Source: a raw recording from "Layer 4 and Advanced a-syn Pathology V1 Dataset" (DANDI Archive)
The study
Alpha-synuclein preformed fibrils, which seed Lewy-like aggregates, were injected into mouse primary visual cortex (V1), and neuronal calcium was imaged there in vivo, in layer 4 at 3-6 months after injection and, in another mouse line, at an advanced stage of pathology.

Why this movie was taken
It is one of many runs, visual stimulation or spontaneous, collected to follow V1 activity; it was not chosen for what it shows. Live Scnn1a-Cre:GCaMP8s mouse 1152, 4 months after injection; whether it received fibrils or was a control is not stated. The run is labelled DG, read as drifting gratings; stimulus times are not stored. Two-photon imaging of GCaMP8s, targeted mainly to layer 4 excitatory neurons; it brightens when they fire and does not label aggregates. Left: fluorescence, fixed contrast. Right: same field, dF/F above each pixel's 30th percentile in this clip, black 0% to white +80%; decreases are not shown, fine speckle is noise and embossed edges are motion. The clip has 150 frames, 0.4 s apart (0-59.6 s), each averaging 4 raw frames taken at 10 Hz, from the middle of a 150 s run; brief events are blurred. Frames were rigidly aligned, resized and smoothed. No scale; orientation uncertain.

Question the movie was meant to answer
Which labelled cells, if any, change in calcium during the run, when, and are the changes isolated or shared between cells?

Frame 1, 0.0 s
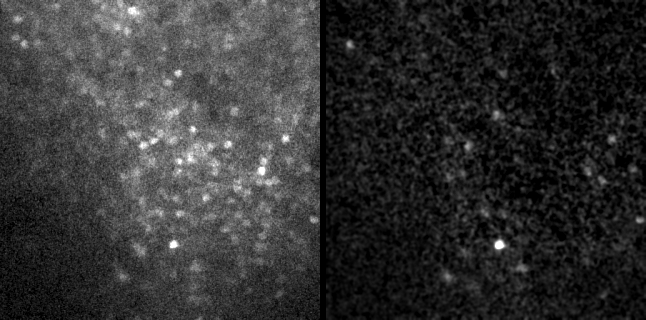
The cells here are mainly layer 4 excitatory neurons of mouse V1, the layer that in general takes the densest visual input from the thalamus and passes it on through local recurrent connections and up to layer 2/3. When such a neuron fires, voltage-gated channels admit calcium, GCaMP8s binds it and brightens, and the signal fades as the cell pumps calcium out. Drifting gratings, if shown here, should recruit whichever cells prefer that orientation and direction. Fibril-seeded alpha-synuclein could disturb this by impairing synapses or excitability, but this mouse's treatment is unknown and aggregates are not labelled, so the movie can test only who is active and with whom.

At this moment activity is sparse. One neuron below the main cluster of somata is well above its own baseline, saturating the dF/F scale, so it has probably just fired a burst. About ten scattered cells are weakly raised, which could be modest firing or calcium left from spikes before the clip. Among them is a very bright soma at the cluster's side, about 30% above its own baseline; most of its constant brightness probably reflects high indicator expression or resting calcium. Most other somata in the cluster are visible yet near baseline, and nothing yet suggests a population-wide response.

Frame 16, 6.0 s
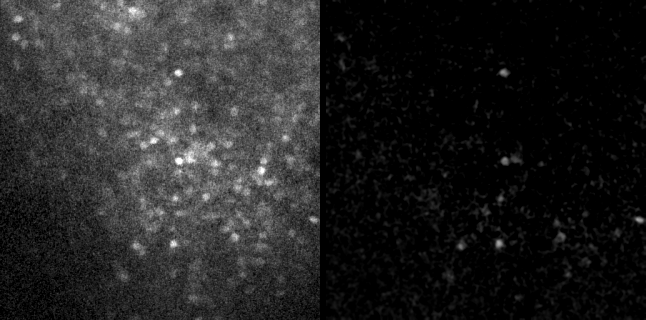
The strongly active neuron below the cluster keeps firing, probably for more than 5 s, and then quietens: it stays at or near the top of the dF/F scale through 5.6 s, although its brightness begins to sag from about 4.8 s, and by 6 s it is down to roughly 50% above baseline. In V1, GCaMP8s signals fall by half in a median of about 0.14 s after a grating ends (PMC10060165), so one burst, as I suggested earlier, fits less well than repeated spiking.

Other cells take separate turns. Two on the side of the very bright soma rise around 2-3 s and then fade. A neuron above the cluster and one inside it become clearer toward 6 s, as a cell at the field edge stays raised. This staggered turnover argues against one shared burst; different stimulus preferences or spontaneous firing could explain it.

By 6 s the diffuse background has also dropped across the field, perhaps through quieter neuropil, though slight focus or brightness changes could do the same, so simultaneous dimming of cells is weak evidence of silence.

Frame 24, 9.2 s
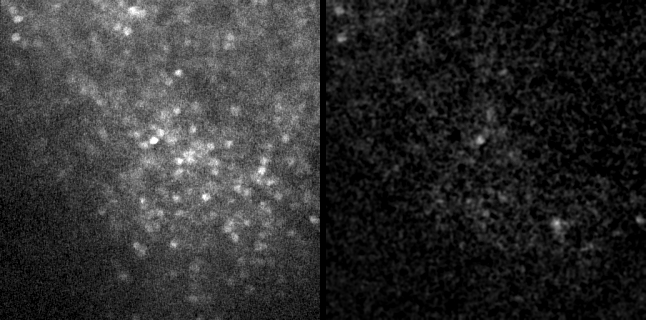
Activity passes to a different small set of layer 4 neurons. The cell inside the cluster peaks at about 6.4 s and is nearly back to baseline by 7.2 s. The cells above and below the cluster also fade. The quietened cells stay low or only weakly raised when the background recovers from 7.6 s, so field-wide dimming does not explain their decline; they have probably stopped or slowed firing while calcium is cleared.

A neuron on the far side of the cluster from the very bright soma rises by 7.6 s and stays raised to 9.2 s, which suggests repeated spiking. Near the cluster's lower flank, one cell or a close pair flickers up at 8 s, weakens, then is clearly stronger at 9.2 s, as two cells in a far corner also rise. The edge cell's long elevation is now waning.

The diffuse return, strongest around the cluster at 9.2 s, could be neuropil input or a focus or brightness shift. The cells' staggered timing still argues against one common burst.

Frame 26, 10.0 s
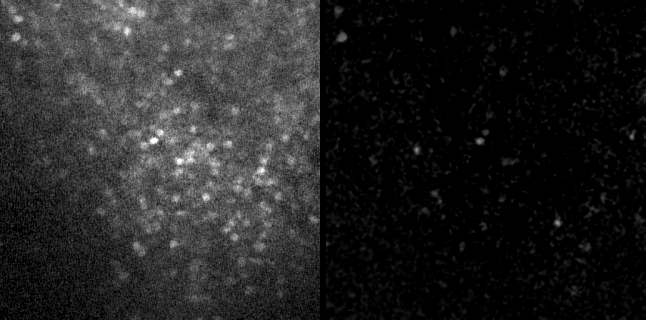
A few separate layer 4 neurons remain active while the diffuse signal falls away around them, so their calcium rises are not just the field-wide brightening seen at 9.2 s. The neuron on the far side of the cluster from the very bright soma, active since 7.6 s, is still raised at 10 s, with a weak rise in its immediate neighbour; a signal held for over two seconds suggests repeated spiking. The very bright soma itself stays at baseline, so its brightness need not mean firing now.

An outlying cell beyond that far-side neuron joins at 9.6 s and persists. The lower-flank signal contracts to one compact soma, and one far-corner cell stays up while its partner weakens. The edge cell returns to near baseline.

These elevations overlap, but the outlying cell starts later and most somata stay near baseline. Partly shared input or chance overlap could explain this; a population-wide burst fits poorly. The diffuse drop may be quieter neuropil or a focus or brightness shift.

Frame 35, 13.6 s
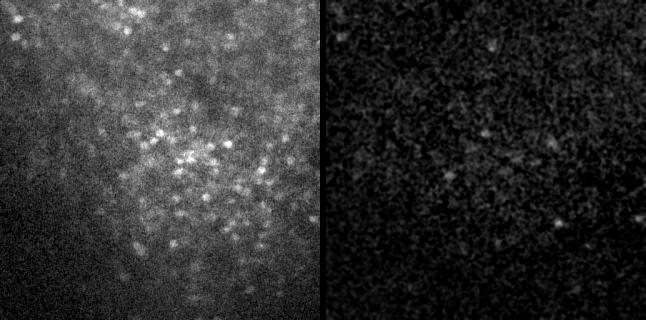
A new set of layer 4 neurons takes over in staggered order as the earlier one quietens. The far-side neuron falls back by 10.8-11.2 s and stays low even as the diffuse signal returns, so its calcium is probably being cleared after firing.

Its immediate neighbour then rises from 12 s, peaks at 12.4-12.8 s and wanes by 13.6 s. Rising without the far-side neuron, it is probably firing on its own. A neuron across the cluster, toward the very bright soma, starts by 11.2 s, peaks at 12.4 s and is weak by 13.6 s, while the very bright soma shows only a small rise at 11.2-12.4 s. Of two cells far above, one is up from 11.2 to 12.8 s; the other appears at 12.4 s and persists.

Several elevations overlap near 12.4 s, but onsets differ by about a second and most somata stay near baseline. Partly shared input or chance overlap could explain this; a common burst fits poorly.

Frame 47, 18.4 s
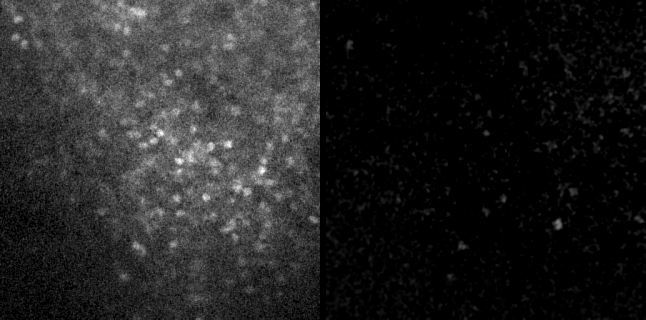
Several layer 4 neurons now become active almost together, the clearest overlap so far, but still a small subset. The two neurons that peaked together near 12.4 s, on opposite flanks of the cluster, strengthen again by 14.4 s and peak around 15.2-16 s, one near the top of the dF/F scale; two cells above also appear by 14.4 s, as one already active farther up persists. Common visual drive or recurrent input could align them, although most somata stay near baseline and chance overlap remains possible.

The flanking pair then declines by 16.8 s while the diffuse signal rises, so these cells have probably slowed firing and are clearing calcium. A lower-flank neuron stays raised throughout and is stronger at 16.8-17.6 s, suggesting continued spiking. A few other cells below emerge weakly by 17.6 s as the upper ones fade.

The diffuse signal falls again by 18.4 s. It has now risen about every 4 s, near 1.2, 5, 9.2, 13.6 and 16.8 s, a regularity that suggests repeated gratings driving the neuropil; in layer 2/3 of V1, neuropil follows gratings more reliably than single somata (PMC5519560). A focus shift is not excluded, and cells that dim with it are not clearly silent.

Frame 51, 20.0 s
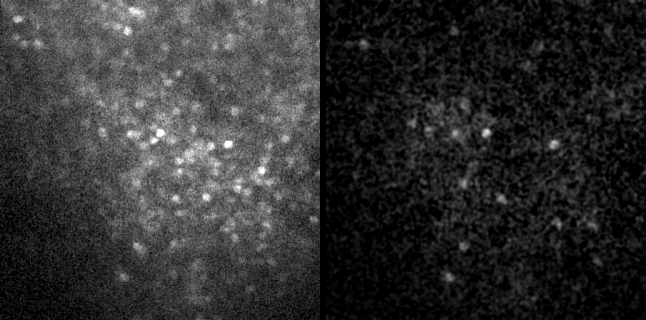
The same two flanking layer 4 neurons that peaked near 15-16 s become active again, about 4 s later, and their calcium climbs while the field is still dim. The one toward the very bright soma is distinct by 18.8 s, is strong by 19.2 s and holds to 20.0 s, suggesting continued spiking. Its partner at the upper cluster is faint at 18.8 s and keeps rising to 20.0 s, so its firing probably builds more gradually. With the overlaps near 12.4 and 15-16 s this is their third joint rise, roughly one per diffuse cycle, which makes shared drive more plausible, though two cells cannot exclude chance.

The lower-flank neuron weakens after 18.4 s and does not recover its strength as the background returns, so it has probably slowed firing. An isolated cell below the cluster strengthens modestly from 19.2 s.

By 20.0 s the diffuse signal has recovered, most clearly beside the slower-rising cell, where several somata are weakly raised. That local patch suggests neuropil input or weak local firing, and the field-wide part fits the next beat of the 4 s rhythm.

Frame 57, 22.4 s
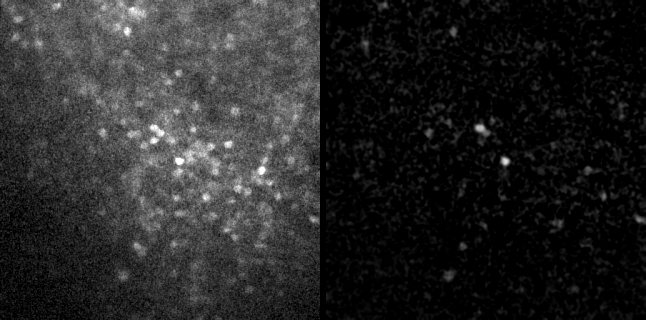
A central neuron of the cluster fires hard and abruptly as the previous pair quietens, so activity again passes between individual layer 4 cells. It is indistinct from its surroundings at 21.2 s, saturates the dF/F scale at 21.6 s, stays high at 22.0 s and is slightly weaker at 22.4 s. A brief burst followed by calcium clearance would fit, though clipping hides the true peak.

Of the earlier pair, the faster riser fades by 21.2 s. The slower one is clearly declining by 21.6 s, after a close neighbour rises briefly at 20.8-21.2 s. Another neuron touching it then appears at 22.4 s. Such close cells could share input, but their different timing argues against one common event.

Two cells below the cluster and one on its lower flank stay raised to 21.6 s, then weaken as the diffuse signal drops, so their silence is uncertain. The central and touching neurons stand out despite that drop, which supports real local firing.

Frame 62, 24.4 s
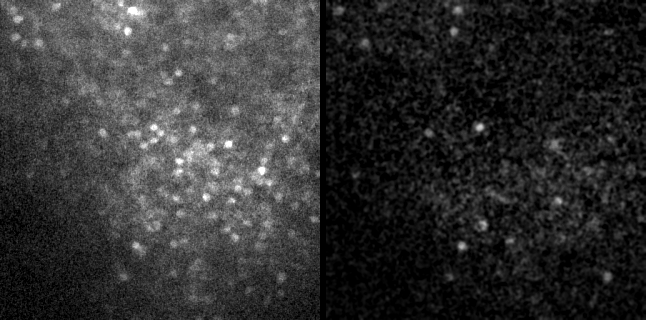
The central neuron stops firing or slows sharply and clears its calcium: its signal falls steadily from 22.4 s and is lost in the background by 24.0 s. That smooth decline, while the field is still dim at first, supports the brief burst suggested earlier. Of the touching pair at the upper cluster, one soma stays raised to 24.4 s, suggesting continued spiking, while its partner fades.

Other layer 4 neurons join separately. One on the flank near the very bright soma rises at 23.2 s and remains modestly raised, as does a lower-flank cell. A neuron below the cluster fades, then clearly rises again at 24.0 s; its neighbour becomes distinct at 24.4 s, along with an isolated cell farther below.

The diffuse signal returns first around the bright-soma flank at 23.6 s, then more widely. This uneven spread could be neuropil activity, although uneven focus change remains possible. The compact somata stand out above it, still without a common onset.

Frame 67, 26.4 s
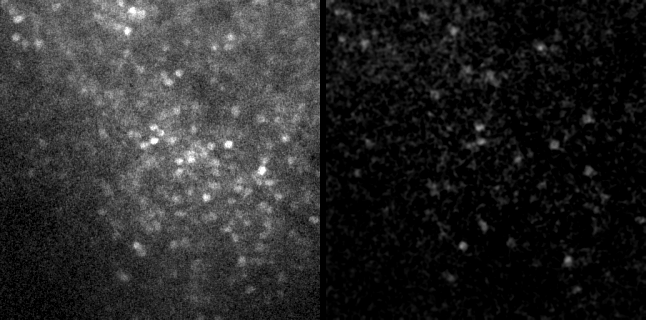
Firing shifts to the flank around the very bright soma while two neurons below the cluster quieten gradually. Those two stay raised to 25.6 s, longer than a single brief burst would predict, so they probably spiked repeatedly before slowing; they are still weakly raised at 26.4 s. The isolated cell farther below fades by 25.2 s.

A neuron below the bright-soma side is faint at 25.2 s, peaks at 26.0 s and then begins to decline. The bright soma itself rises modestly from 25.6 s, and a cell above it on the same flank joins at 26.0 s. At the upper cluster, one soma remains raised throughout and a close neighbour brightens only at 26.4 s, as do a couple of cells above.

The diffuse signal is high to 25.6 s, then falls steeply, its seventh rise and fall at about 4 s spacing, so quieter neuropil after a stimulus is the likeliest reading. These late cells rise or persist against that fall, which supports real firing. Their clustering near 26 s could reflect partly shared drive, but onsets remain staggered and responses modest.

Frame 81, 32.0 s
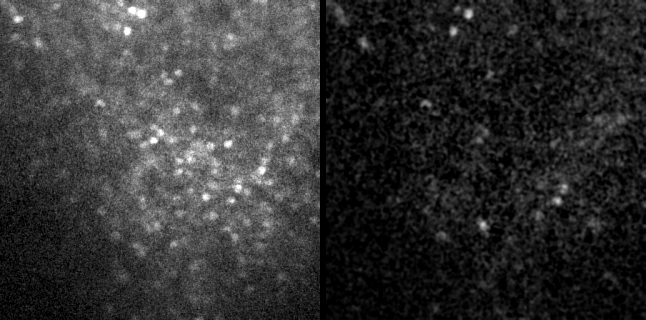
Firing concentrates in the tight group at the upper cluster, then passes to cells elsewhere. One soma there climbs from 26.4 s, is near the top of the dF/F scale from 27.6 to 29.2 s and is close to baseline by 31.2 s. It is the far-side neuron that was active at 7.6-10.4 s, and its decline spread over about two seconds suggests tapering spikes rather than one brief burst. Its touching neighbours are moderately raised at 28.4 s but mostly fade by 29.2 s, so they probably share some input while differing in how long they fire.

The bright-soma flank quietens by 28.4 s and mostly stays low as the background returns, so those cells have probably slowed or stopped firing.

By 32.0 s two neighbouring lower-flank neurons are active, one already weakly raised at 30.0 s, along with a cell below the cluster and two far above. This is partial overlap, not a population burst. The diffuse signal peaks weakly near 28.8 s, dips near 27 and 30 s, then returns by 32 s, keeping its 4 s spacing, with an uneven band above the bright-soma flank that probably reflects neuropil activity.

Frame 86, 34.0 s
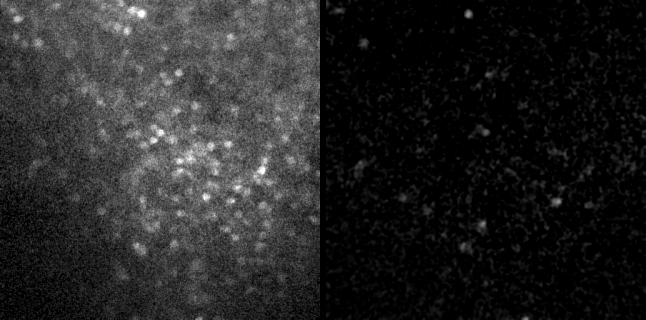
Neighbouring layer 4 neurons that were active together now separate, with one sustaining its calcium while its partner quietens. Of the two lower-flank cells, one fades into the background by about 33 s; the other dips at 32.8 s but is distinct again from 33.2 to 34.0 s, which suggests renewed or continued spiking. The two cells far above split likewise: one persists, while the other is down by half at 33.6 s and almost gone by 34.0 s. Any input such pairs share therefore does not fix how long each fires.

The neuron below the cluster peaks near 32.8 s and declines gradually, so its firing probably tapers. A neighbour farther below becomes clear only at 33.2 s and is weakening by 34.0 s, again a staggered sequence rather than a joint event.

The diffuse signal peaks at 32.4 s, lingers around the lower cluster, then drops field-wide by 34.0 s, in step with its 4 s rhythm, so probably through quieter neuropil. The few somata still raised against that drop are probably truly active; fading in the others at 34.0 s is less certain.

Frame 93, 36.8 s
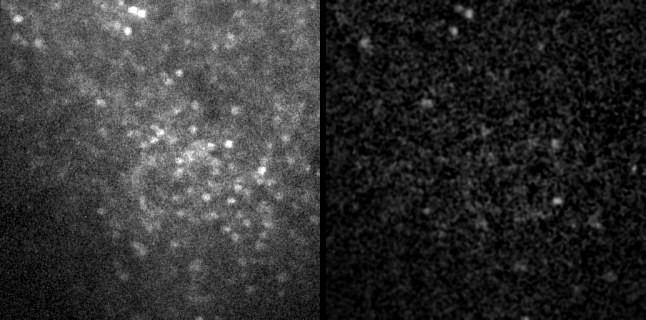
Layer 4 firing again shifts between small groups, while one lower-flank neuron keeps its calcium raised almost throughout. Its signal stays distinct as the field dims, weakens at 35.6 and 36.4 s and is strong again at 36.8 s. With GCaMP8s decaying quickly, this suggests repeated spiking rather than calcium left from one burst.

Far above, the cell already active is joined by two neighbours by 34.8 s, while the diffuse signal is still low, so they are probably firing and may share input. On the cluster's flank, the neuron toward the very bright soma rises by 35.2 s and holds a modest plateau from 35.6 to 36.8 s. A neuron above the cluster joins only at 36.4 s and strengthens, again a staggered sequence rather than a common burst.

The two cells below the cluster fade by about 35 s and barely recover as the diffuse signal returns from 36.0 s, so they have probably slowed or stopped firing. That even, field-wide return fits the next beat of the 4 s rhythm and is probably neuropil, though a focus shift is not excluded.

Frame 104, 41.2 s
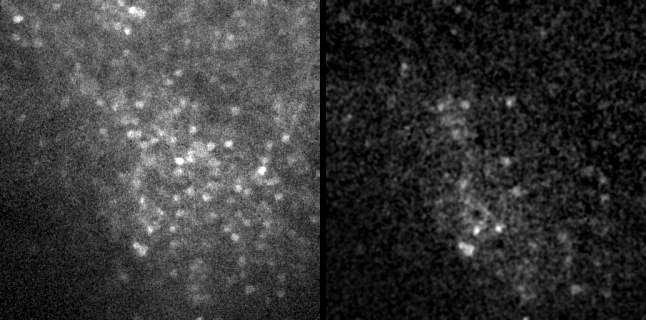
Layer 4 activity shifts from two central neurons to a band along the flank opposite the very bright soma, the most regionally grouped response so far. The lower central neuron saturates the dF/F scale at 37.6 s and stays above its surroundings through 39.6 s, suggesting continued, tapering spiking. Its upper companion fades sooner and rises again by 41.2 s. The lower-flank neuron's long elevation ends by 38.4 s, as the very bright soma becomes active and stays raised to 40.4 s.

Several somata at the band's upper end emerge from 39.6 s and are clearer by 40.4 s. By 41.2 s diffuse signal extends down the flank, about twice as strong there as on the opposite side, and a close pair, weakly raised since 37.6 s, strengthens. Of two compact somata beside it, the one below the cluster is silent at 40.8 s and strongly raised one frame later, an abrupt local onset.

The peaks at 37.2 and 41.2 s keep the 4 s rhythm, and several cells start on each, so a shared visual stimulus is the likeliest trigger; local recurrent excitation could add to it, with neuropil supplying the haze. The order hints at spread, but separate inputs could produce it. Most other somata stay near baseline.

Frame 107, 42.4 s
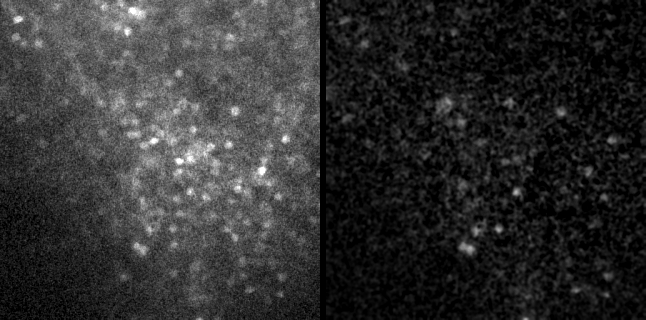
The regional response along the flank breaks up, leaving a few layer 4 neurons active after the signal between them has gone. The lower flank is strongest at 41.2-41.6 s, then its haze thins at 42.0 s and is almost lost by 42.4 s. The close pair stays raised, but one member loses about a quarter of its signal and the other about half by 42.4 s, so their spiking is probably tapering. The two compact somata above it also fade but remain distinct, as cells slowing and clearing calcium would. A faint patch persists at the band's upper end.

Because these somata outlast the haze, they were not simply lifted by it. The haze was probably neuropil input that ended, since the field-wide fall comes at the usual point of the 4 s rhythm. No further spread appears, so the earlier hint of propagation gains no support.

Elsewhere, one central neuron peaks at 41.6 s and is nearly gone by 42.4 s, while a neighbour stays raised. Another cell, on the upper side toward the very bright soma, becomes distinct only at 42.4 s, so turnover continues.

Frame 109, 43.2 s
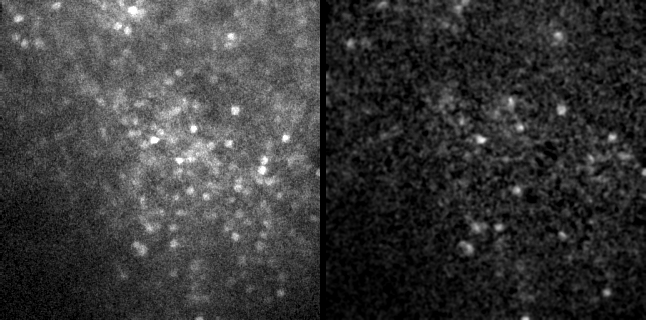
About seven layer 4 neurons become active together at 43.2 s, one of the largest joint onsets so far. Cells at the cluster's upper part, far above it, on its lower flank, at the field edge and well below it brighten within one 0.4 s step as the diffuse signal rises; they are scattered, so a shared input reaching separate cells fits better than local spread. Slight embossing shows some tissue movement, but the sideways shift is far smaller than a soma, so it cannot by itself make widely separated cells brighten. A small change of focus is harder to exclude: one of the close lower-flank pair looks ring-like, as a GCaMP-filled cell with a dark nucleus would if the plane shifted, and weak changes here remain doubtful. Most somata still stay near baseline, so this is a small-group response, not a population burst.

The close pair is already weaker at 42.8 s, before this step, so its firing was probably tapering. A central neuron stays raised throughout, as do the soma below the cluster that began at 41.2 s and the cell toward the very bright soma, consistent with continued spiking.

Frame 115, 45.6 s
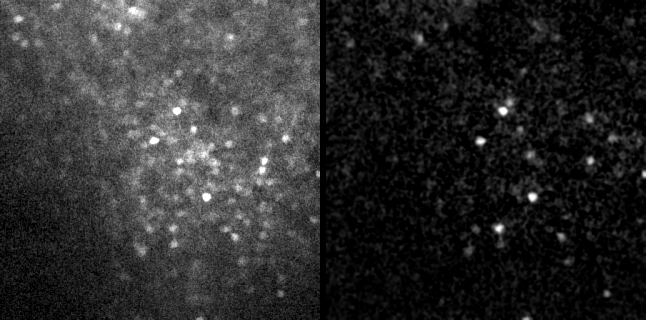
Most of the layer 4 neurons that brightened during the movement at 43.2 s were genuinely firing, since their calcium outlasts it. The strongest upper-cluster soma intensifies by 44.0 s and stays high for about two seconds, suggesting repeated spiking. The field-edge cell also persists, and a lower-flank cell strengthens to a plateau from 44.0 to 45.2 s. The cell far above fades by 44.4 s, so its rise remains ambiguous. The soma below the cluster, raised since 41.2 s, climbs to the top of the dF/F scale by 44.4 s and holds there, so its firing is probably sustained.

Turnover continues around these cells. The soma beside the very bright one rises at 44.0 s and peaks at 44.4-44.8 s without a matching rise in its neighbour. A neuron on the cluster's lower side emerges at 44.8 s and another, in its upper part, at 45.2 s; both are near the top of the dF/F scale by 45.6 s while the diffuse signal falls, so focal firing is likely. Each touches a weaker neighbour with different timing. One of the lower-flank pair and the central neuron quieten; the other member fires again from 43.6 to 45.2 s. Shared input may overlap some responses, but staggered onsets still argue against a population burst.

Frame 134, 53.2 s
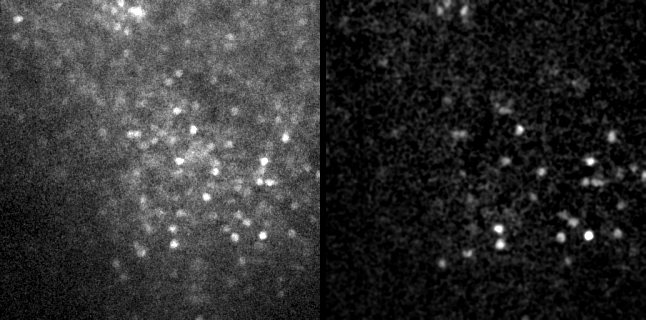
Layer 4 firing leaves the upper cluster and builds among cells below it and on the flank beside the very bright soma, opposite the one that responded near 41 s, giving another regionally grouped phase. The two strong upper neurons fade by about 49.6-50 s, followed by the lower-side cell. The neuron below the cluster, active since 41.2 s, stays high through deep diffuse dips at 46.8 and 50 s and on to 53.2 s. GCaMP8s decays too fast for one burst to explain this, so repeated spiking is likely. Its close neighbour, the cell that fired at the start of the clip, joins only from 50.8 s.

Recruitment is gradual: a lower-flank neuron starts at 47.6 s, is at the top of the scale by 49.2 s and stays near it, and by 52.0 s several flank cells, including a side-by-side pair, are also active. Shared visual or recurrent input could favour this region, and new cells tend to join at 47.6-48 and 51-52 s as the diffuse signal rises, but onsets spread over seconds fit poorly with one synchronous burst. An upper-cluster neuron is strong at 48.0 s, weakens, then rises again at 52.0 s, one diffuse cycle later, suggesting two firing episodes. The diffuse signal is higher by then, but the compact somata exceed it.

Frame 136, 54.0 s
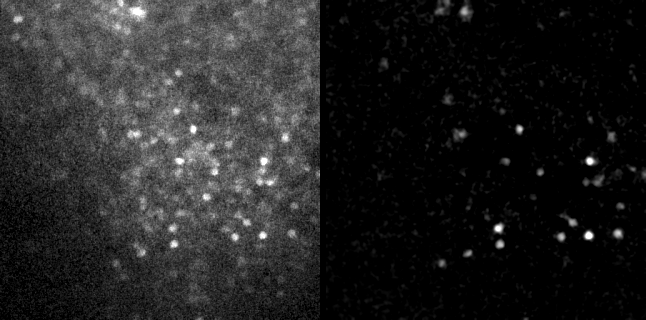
The regional phase narrows to a core of layer 4 neurons that keep firing as the signal around them falls away. The saturated lower-flank neuron and a strong flank cell above it stay at or near the top of the dF/F scale to 54.0 s. Because GCaMP8s decays quickly, this suggests continued spiking, although clipping could hide a slow decline. An outlying lower-flank cell strengthens against the diffuse fall, so it is probably still being recruited.

Other members are leaving. Of the two neurons below the cluster, one stays high while the other weakens from 53.6 s, and the side-by-side flank pair loses strength by 54.0 s. Neighbours that overlapped therefore again differ in how long they fire, so any shared input does not set a common end.

The diffuse drop is field-wide and comes at the usual point of the 4 s rhythm, so it is probably quieter neuropil. It still lowers the signal over every soma, so modest dimming of the weaker cells is poor evidence that they stopped. The upper-cluster neuron in its second episode remains distinct.

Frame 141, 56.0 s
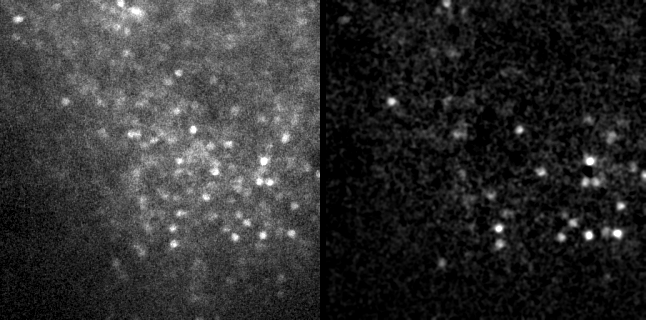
The core of active layer 4 neurons keeps firing through a deep diffuse dip, and some apparent dropouts return. The lower-flank neuron, the strong flank cell above it and one neuron below the cluster stay near the top of the dF/F scale throughout, which suggests sustained spiking. The outlying lower-flank cell dims at 54.4-54.8 s, then exceeds its earlier level by 55.6 s. The side-by-side pair also returns as two distinct somata, so my reading that it was leaving was probably premature; the dip hid some of its signal, though renewed firing is possible too.

Two changes do not follow the background. A central neuron fades by 55.2 s and stays low as the field recovers, so it has probably slowed. An isolated neuron on the far side of the cluster from this flank is faint at 55.2 s and strong from 55.6 s, a local onset. Activity therefore remains flank-weighted but not confined there. The field-wide recovery is on time for the 4 s rhythm, so it is probably neuropil responding to the next stimulus.

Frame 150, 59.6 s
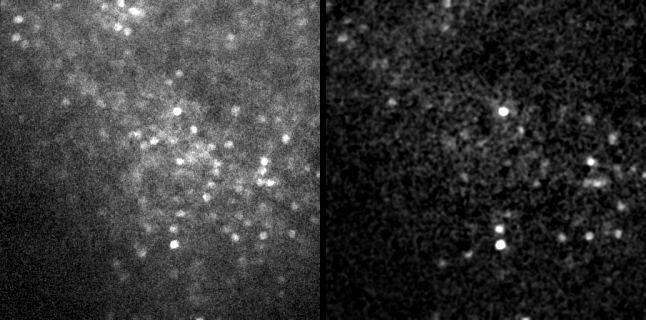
The flank-weighted phase weakens in part as firing strengthens in layer 4 neurons below and at the top of the cluster. A lower-flank cell beside the saturated one climbs from 55.2 s to the top of the dF/F scale by 56.8 s, then drops by 58.4 s. Its two neighbours in the row decline more gradually and do not regain their strength at 59.6 s, when the background partly recovers, so their spiking has probably tapered. The strong flank cell and the side-by-side pair remain raised.

Of the two neurons below the cluster, the weaker one saturates between 57.6 and 58.4 s and stays high while its partner stays active, a late local onset. An upper-cluster neuron builds from 58.4 s to saturation at 59.6 s, probably through accumulating spikes, as the neighbour in its second episode and the isolated far-side cell fade.

Over the clip, somatic calcium changes are mostly staggered, with some small-group overlap but no convincing burst of the whole soma population. The diffuse signal is different: it has risen about every 4 s to the end, as a shared response to repeated gratings would. Without stimulus identities, neither grating tuning nor any pathological effect can be inferred.

